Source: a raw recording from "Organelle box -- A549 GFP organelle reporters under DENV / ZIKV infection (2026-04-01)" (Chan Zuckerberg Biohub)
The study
Live A549 human lung adenocarcinoma cells, each well carrying one GFP-tagged organelle marker (SEC61B, TOMM20, EEA1 or CLTA), were imaged in 3D on a spinning-disk confocal, uninfected or after Dengue or Zika virus was added, in replicate wells.

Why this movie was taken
It is one field of many in a systematic collection, not chosen for what it shows. This is well A5, Zika virus condition. Left panel: GFP-SEC61B, marking endoplasmic reticulum, as the archive's maximum projection, which may not span the cells' whole depth; gamma 0.7, fixed contrast, brightest parts can saturate. Right panel: label-free phase of the same field, one plane, reconstructed from brightfield. 0.352 µm per pixel. Only four frames, at 0, 6, 12 and 18 h after the first; filming began a few hours after virus was added, exact delay and dose not given. No channel reports which cells are infected, and the archive's predicted nucleus and membrane channels are not shown. Cells can move, divide or detach unseen between frames. No correction for bleaching, drift or focus was added. Uninfected (A1, A2) and Dengue (A3, A4) fields share the marker and layout.

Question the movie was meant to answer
Do ER reporter distribution and brightness, cell shape or cell number change over 18 h in a Zika-exposed well, and if so, when and in which cells?

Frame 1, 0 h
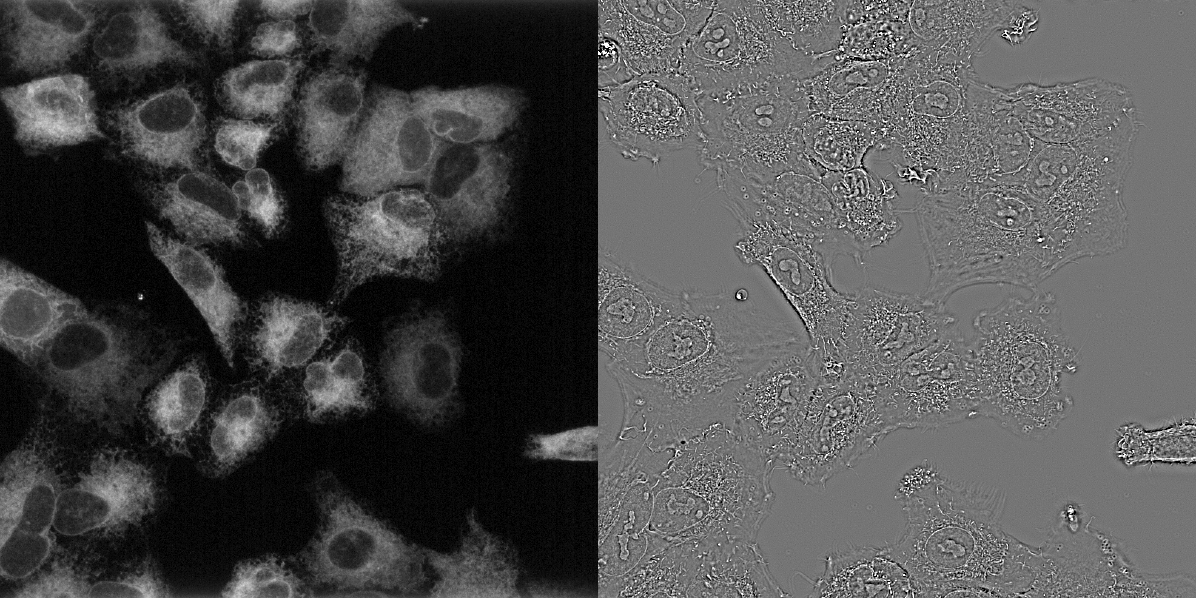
These A549 lung epithelial cells carry GFP-SEC61B, a subunit of the Sec61 channel through which ribosomes feed new proteins into or across the ER membrane. Because it sits in that membrane, it outlines one continuous compartment: nuclear envelope, dense perinuclear ER and peripheral tubules. Zika depends on this compartment. In other work its polyprotein is made at the ER, and its RNA is copied in pockets of ER membrane, often clustered near the nucleus. The experiment asks whether exposure visibly reorganises the network or costs cells.

At this point, some hours after virus was added, the cells are mostly spread and attached in loose islands with open substrate between them, and phase shows nucleoli and granular cytoplasm. Most keep a recognisable ER, with a rim around a dim nucleus and a fine mesh thinning toward the edge. They are not uniform. Several smaller cells hold bright ER massed on one side of an off-centre nucleus, and some have lobed or paired nuclear profiles, while broad, flat cells are dimmer. One-sided ER could be early viral remodelling, but uneven reporter expression, cell thickness and A549's normal nuclear irregularity could also explain this variety. Without an infection marker, this frame is a baseline, probably not a pre-infection one.

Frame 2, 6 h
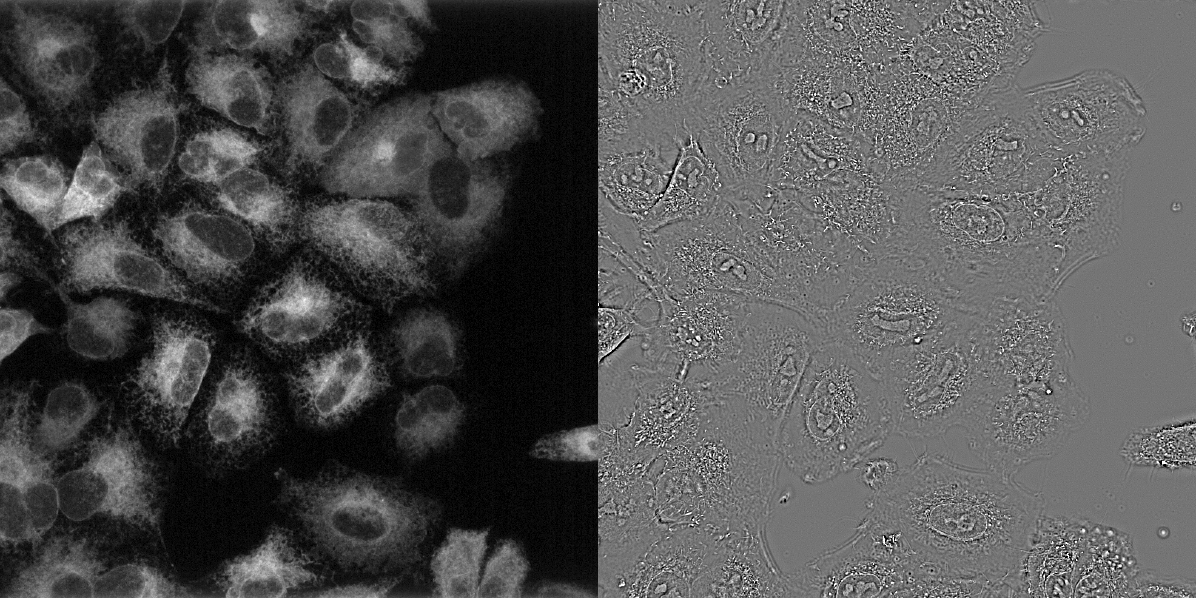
The Zika-exposed cells are still spreading, moving and probably dividing, so no general cytopathic effect is visible yet. The central islands have closed much of the open substrate between them, and many cells spread a clear peripheral mesh of ER tubules. At the right edge of the central group, two similar dim cells sit where one broad, equally dim cell lay; matching reporter levels make them probable daughters, though the division went unseen.

The ER changes in only a few cells. One cell in the upper-right island, evenly labelled before, now has a compact SEC61B-rich patch about 8 µm across beside its nucleus, and a cell at the top edge has a similar one. In other work Zika condenses the ER beside the nucleus into a replication compartment [PMC8699624], so these are candidates for infection. A central cell's ER, already one-sided, is brighter against an indented nucleus, but it grades into the mesh as it does in many uninfected cells and is a weaker candidate. Near the lower edge, two compact cells with bubbly margins stand about where one cell lay; they could be recent daughters or retracting, stressed cells.

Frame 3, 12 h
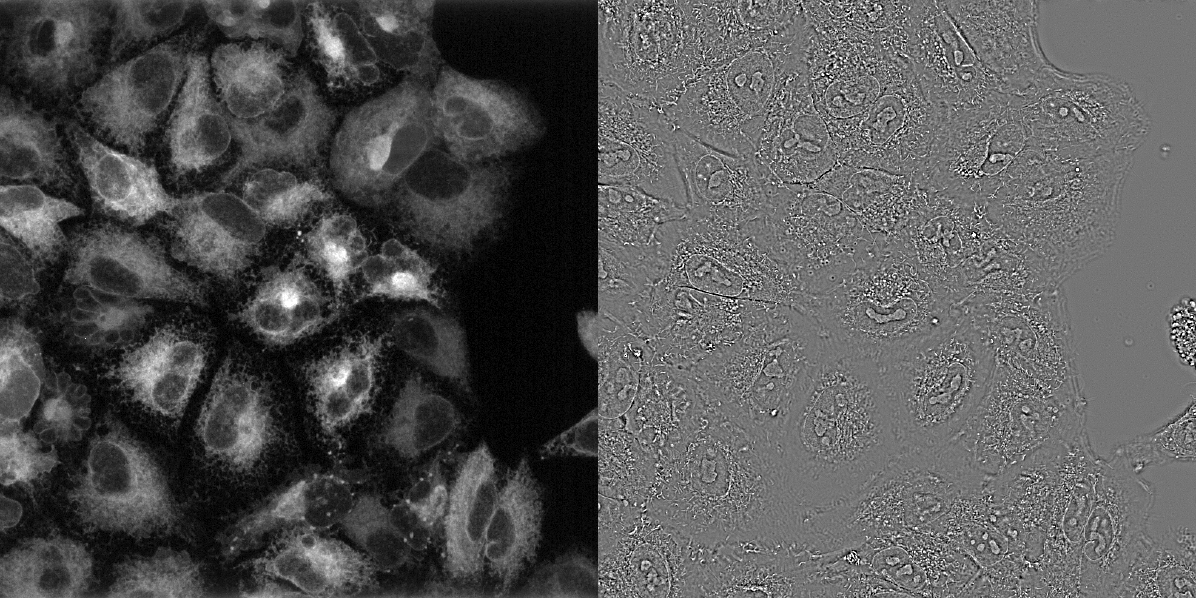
The ER is now compacting beside the nucleus in selected cells, while the mesh persists around the compact bodies and in most neighbours. Both cells followed from 6 h have progressed: SEC61B in the central cell has condensed into a bright, round mass about 7 µm across, cradled by a bent nucleus, and the patch in the upper-right island is larger, denser and presses into its nucleus. Just right of centre, two smaller cells with similar masses stand near where one broad cell lay, possibly its daughters; a cell just below centre and others along the top edge also hold dense bodies. Uninfected cells crowd ER beside the nucleus too, but rarely into such sharply bounded bodies, and Zika-infected cells in other work condense ER beside a bean-shaped nucleus over 12 to 24 h [PMC8699624]. Replication membranes are therefore likely, though not proven.

A second change appears in two dim cells on the left, whose smooth nuclei have given way to petal-like, SEC61B-rimmed compartments around a small ER core. These are probably nuclear lobes; uninfected A549 nuclei also form lobes, but fewer per cell, and smooth nuclei 6 h earlier make a faulty mitosis less likely than inward pulling by the cytoskeleton. ER-derived vacuoles remain an alternative.

Near the lower edge, dim cells carry SEC61B puncta along their margins, a possible sign of ER fragmentation. Cells still fill the islands, and the lower compact pair has probably spread, favouring recent daughters over dying cells.

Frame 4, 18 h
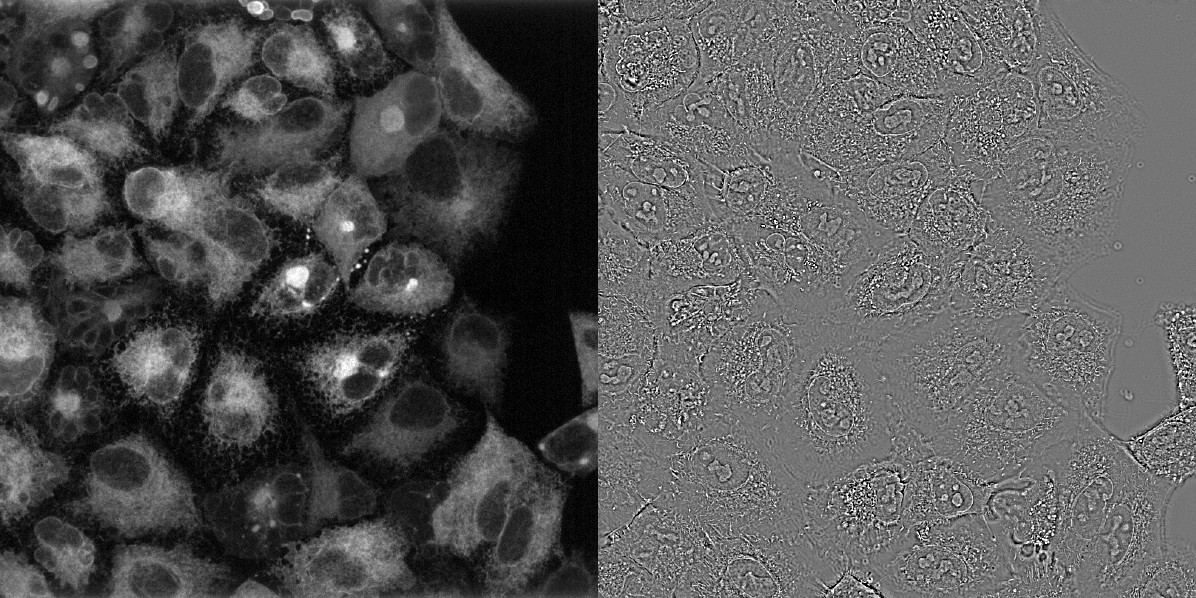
More cells now concentrate ER in a compact juxtanuclear body, while spread ER persists around it. The central cell's SEC61B mass is sharp-edged and sits in a deep nuclear notch. The upper-right candidate's wedge has become a round disc, no longer brighter than at 12 h, so the body is rounding up rather than still gaining reporter. The two smaller cells to the right have probably re-spread; their bodies have shrunk from about 8 to 9 µm to under 5 µm, and the ER around them has turned from open mesh to a smoother, denser layer. A dim cell at the upper left holds several separate rounded bodies, and a cell at the right edge, meshed at 12 h, now shows little more than a rim around its nucleus with bright clumps.

The petal cells on the left keep lobes arranged around a rounder core, and lobed nuclei are common elsewhere. Lobing alone is weak evidence of infection, since uninfected A549 cells show it too, but cores and many-lobed nuclei coincide here. In other work on A549 cells, Zika gathers its replication membranes at the microtubule-organising centre inside a vimentin cage [PMC13288479], which could deform the nucleus. Reporter-induced stacking is less likely as the sole cause, because uninfected cells with the same reporter rarely form such bodies.

Mass death is not visible: the islands remain full, and a rounded, blebbed cell at the right edge has probably flattened. One dim cell near the lower edge looks ridged and contracted in phase, and may be dying.

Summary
The ER is one continuous membrane network that makes secretory and membrane proteins. In other work, Zika translates its polyprotein there and builds replication pockets from its membrane. At 0 h, GFP-SEC61B already differed in brightness and layout between these A549 cells, but most kept a nuclear rim and a peripheral mesh. By 6 h the islands had widened, with probable divisions, and a cell in the upper-right island and one at the top edge held new SEC61B patches beside their nuclei. By 12 h several cells, including the central cell and two neighbours, had dense bodies pressing into nuclei, and dim cells on the left showed petal-like, ER-rimmed compartments around a small core. By 18 h several bodies were compact and round, some had shrunk, one cell held several, and much of the spread ER persisted. A minority of cells were thus remodelled progressively in an otherwise living, crowded layer. Zika replication membranes are the likeliest explanation: in infected A549 cells they cluster on one side of the nucleus at the microtubule-organising centre by 24 h [PMC13288479], but infection was not measured here.

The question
The movie answers partly. ER distribution changes in a minority of cells, first at 6 h (upper-right and top-edge cells) and clearly at 12 and 18 h. SEC61B brightens locally in the compact bodies, while its mean over cell-covered area stays level; few pixels saturate, but projection and uncorrected bleaching still prevent measuring total reporter. Sharply bounded SEC61B foci are nearly absent at 0 h and number about 13 to 19 at 18 h here and 6 to 12 in one field of the second Zika well, against 0 to 2 in three uninfected fields; a Dengue field resembles the Zika ones. These are single fields with several foci in some cells, and the count misses fainter or broader bodies, but it links compaction to virus exposure. Lobed nuclei and graded juxtanuclear ER do not discriminate, because uninfected cells have both. The islands fill through spreading, migration and probable division, from roughly 33 to 46 cells in view, so no net loss is evident; one contracted cell at 18 h may be dying. Attributing a given cell's change to Zika needs an infection marker.

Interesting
First, dim cells with petal-like compartments, on the left from 12 h, may have multilobed nuclei or swollen ER vacuoles, which Zika causes in other cells [PMC6971992]. Uninfected nuclei reach a few lobes, not this many, and both left-hand cells had smooth nuclei 6 h earlier. I am confident in the pattern, but not its identity. DNA and lamin stains, or the archive's predicted nuclei, would distinguish these.

Second, the two smaller cells right of centre exchange open mesh at 12 h for smooth, even SEC61B signal around shrunken bodies at 18 h, whereas the upper-right cell was smooth from the start. This could be a shift from tubules to sheets or a thicker cell. Stacked ER induced by the reporter is possible but unlikely alone, given the uninfected cells. I am moderately sure of the change and unsure of the cause. Electron microscopy with viral NS3 or double-stranded RNA staining would test it; a monomeric tag alone would not, since stacks can form without GFP dimerisation [PMC2737311].

Third, beads of SEC61B lie between the central cells, a few at 12 h and more at 18 h, and puncta edge dim cells near the lower edge at 12 h. They could be fragmented peripheral ER, retraction remnants or released vesicles; confidence is low. Minute-scale imaging with a membrane dye would show their origin.

